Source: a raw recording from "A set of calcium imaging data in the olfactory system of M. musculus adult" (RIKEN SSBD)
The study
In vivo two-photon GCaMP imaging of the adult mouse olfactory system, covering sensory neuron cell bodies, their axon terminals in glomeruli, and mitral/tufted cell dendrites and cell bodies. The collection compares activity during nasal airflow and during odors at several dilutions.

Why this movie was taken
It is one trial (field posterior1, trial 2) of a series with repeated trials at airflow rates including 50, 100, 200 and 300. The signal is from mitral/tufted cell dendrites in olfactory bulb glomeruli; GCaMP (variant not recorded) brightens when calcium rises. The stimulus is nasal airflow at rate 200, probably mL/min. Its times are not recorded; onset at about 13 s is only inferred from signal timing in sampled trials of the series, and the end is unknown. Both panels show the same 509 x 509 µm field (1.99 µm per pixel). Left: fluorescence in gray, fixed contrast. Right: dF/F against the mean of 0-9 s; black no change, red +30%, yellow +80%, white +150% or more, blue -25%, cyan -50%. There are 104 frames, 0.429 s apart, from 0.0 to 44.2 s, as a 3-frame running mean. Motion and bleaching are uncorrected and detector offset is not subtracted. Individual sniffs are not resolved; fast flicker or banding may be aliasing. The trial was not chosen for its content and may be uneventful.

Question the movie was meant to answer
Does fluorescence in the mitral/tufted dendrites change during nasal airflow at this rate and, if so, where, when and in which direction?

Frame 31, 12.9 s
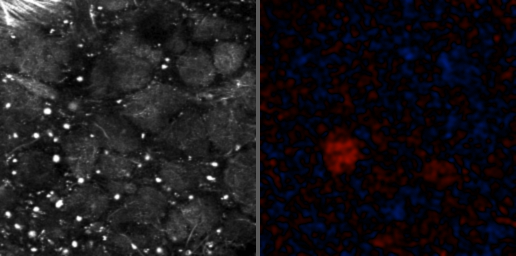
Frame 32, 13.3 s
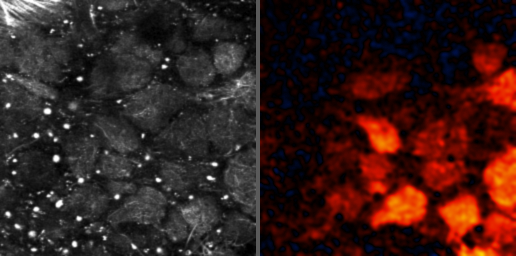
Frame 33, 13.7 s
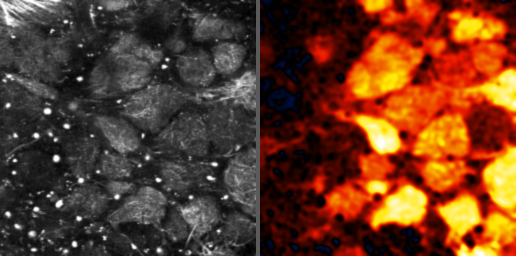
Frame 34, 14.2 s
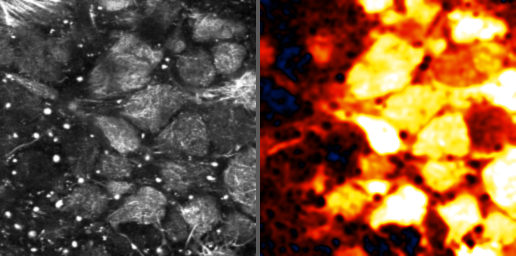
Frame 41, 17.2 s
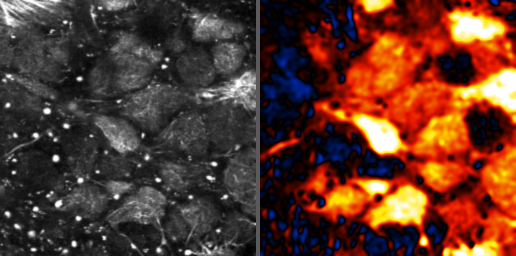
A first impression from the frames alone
The two glomeruli that stir just before airflow are the same two that stay active longest afterwards, yet airflow drives one and suppresses the other. Seen: at 12.0-12.9 s two separate territories rise weakly. By position they match the two that dominate the last 10 s of the trial and rise together near 39.9-40.8 s. The notes named the lower-right one differently at the two times, so this pairing was missed. During flow the left one falls below baseline while the right one is clearly driven. Inference: both may have high resting or breath-driven input, with different tuning to imposed airflow. Spontaneous co-activity with opposite stimulus sign would not fit one shared excitatory drive. With so few events, the pairing could be chance.

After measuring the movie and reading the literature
Shared early flicker of two glomeruli is chance
Two mouse smell-relay clusters that brightened together just before an air stream did so in only one of six trials, although in all five trials with stronger flow air dimmed one, drove the other, and left both brighter until recording ended some 20 seconds later.

Cause could not be tested: there is no breathing trace, zero-flow control or second animal.

Mitral/tufted dendrites here answer air glomerulus by glomerulus. The first reader saw two, a round one on the left (A) and a small one on the right (B), brighten together just before flow and stay brightest at the end, although flow dims one and drives the other.

That holds in this trial. With fixed masks on registered frames, A and B rise 9-20% at 12.0-12.9 s while the other 20 regions do not; the massive onset comes at 13.3 s, too late for the running mean to explain it. At 19-23 s A is -12% and B +55%; at 35-44 s they lead at +26% and +32%.

The pairing before flow does not hold up: 1 of 6 movies. Some pair co-rises before flow in 4 of 6, and A belongs to one in each of the four with a different partner, as expected of a glomerulus that is often active by itself. After flow the two are uncorrelated (mean r -0.03). Before flow a weak correlation exists (0.25 after common-mode removal, p 0.008), but it drops to 0.15, p 0.13 without the frames just before flow, and there are 231 possible pairs. One breath moving both remains possible: an earlier study saw glomerular transients only with deep breaths.

The aftermath does hold: 5 of 5 trials at 200 or 300 show A suppressed then raised and B driven then slowly decaying. It is not theirs alone, since O, R and S also stay above +5% in 5 of 5. In 200_3 and 200_4 A's late rise is modest (+8 to +9% against a later baseline). At rate 50, one trial, B returns to baseline while A keeps +6%. Drift, mask placement and averaging do not explain it; hand-drawn masks and uncorrected offset make sizes approximate.

High resting input is plausible, as A and B rank second and third of 22 in resting fluctuation, but outside A, B and S fluctuation does not predict after-activity (rho 0.17). Simple rebound fails too: D is suppressed equally and does not stay raised.

Uneven resting activity tied to airflow, inhibited and OFF cells, and prolonged post-odor signals are known. The plain-air after-effect was not found in what I read, but the probable source paper could not be opened.

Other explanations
R1. A specific A-B pair with shared drive, about 12%. For: pre-flow mean r 0.36 over 6 movies (94th percentile of 231 pairs); with common mode removed r 0.25, derangement p 0.008. Against: without 11.6-12.4 s in every movie r 0.15, p 0.13; the pair was chosen from this event and p is not corrected for 231 pairs; post-flow r about 0.
R2. A deeper breath or movement moved both; about 20% as the trigger of this one event. For: Homma 2013 saw glomerular transients without odor only with deep breaths. Against: none of the other 20 ROIs rises. Not testable without breathing.
R3. Early leak of the air stream, about 2%. Against: 0 of 5 repeats; strongly driven glomeruli flat; A is suppressed by air.
R4. Drift, focus, bleaching or trial-baseline shift making the late elevation, about 5%. Against: drift <=0.5 px; patches match single outlines; G is driven yet falls below baseline afterwards in 5 of 5; median starting fluorescence agrees within 3% across movies. For: A's starting level varies by about 12% between movies (0.975-1.091 of this trial), so its dF/F depends on baseline state.
R5. Breathing aliased by 0.43 s frames making B's slow late swings: not excluded.
R6. Simple post-inhibitory rebound for A. Against: D is suppressed as much (-16%) and I by -11%, but neither stays raised (D -0.1 to -5%, I -4 to +4%). B was excited, so rebound cannot cover it.

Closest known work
Nearest opened: PMC3578271 Homma 2013 (passages). Same: spontaneous background activity, OFF and INHIBITED responses, overlapping background rates in ON and INHIBITED cells; glomerular transients without odor only with deep breaths. Differs: odor, juxtaglomerular cells. Left as new: plain-air after-activity in M/T glomeruli lasting to the end of recording, in one excited and one suppressed glomerulus.
PMC13116878 (passages): stable uneven basal glomerular activity, partly airflow-driven. Differs: awake, slow ratio signal, no after-effect in passages read.
PMC8059884 (passages): glomerular M/T suppression, prolonged increases after odor offset (glutamate signal), spontaneous transients. Differs: odor.
PMC3027679 (passages): deodorized flow and its rate change spontaneous mitral firing in rat. Differs: single units; no after-effect in passages read.
PMC4254087 (passages): mitral bursts asynchronous even in adjacent cells, sharing breathing drive only. Fits chance pairing.

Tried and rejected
Rejected: onset bleed-through from the 3-frame mean; drift and duplicate frames; late patches being other glomeruli; mask placement (2 px shifts, 20% shrink); a specific A-B pair (pair rank, cross-trial null, derangement, common-mode removal, exclusion of 11.6-12.4 s, any-pair coincidence count); resting variance as a general predictor of after-activity; suppression as a predictor of rebound. Not possible: zero-flow control, breathing alignment, more trials at 50 or 300 and other animals (five-movie limit). ROIs were hand-drawn; the 3-frame mean makes frames dependent, so z values are descriptive. Values come from the linearised 8-bit gray panel without offset subtraction, so dF/F sizes are approximate.

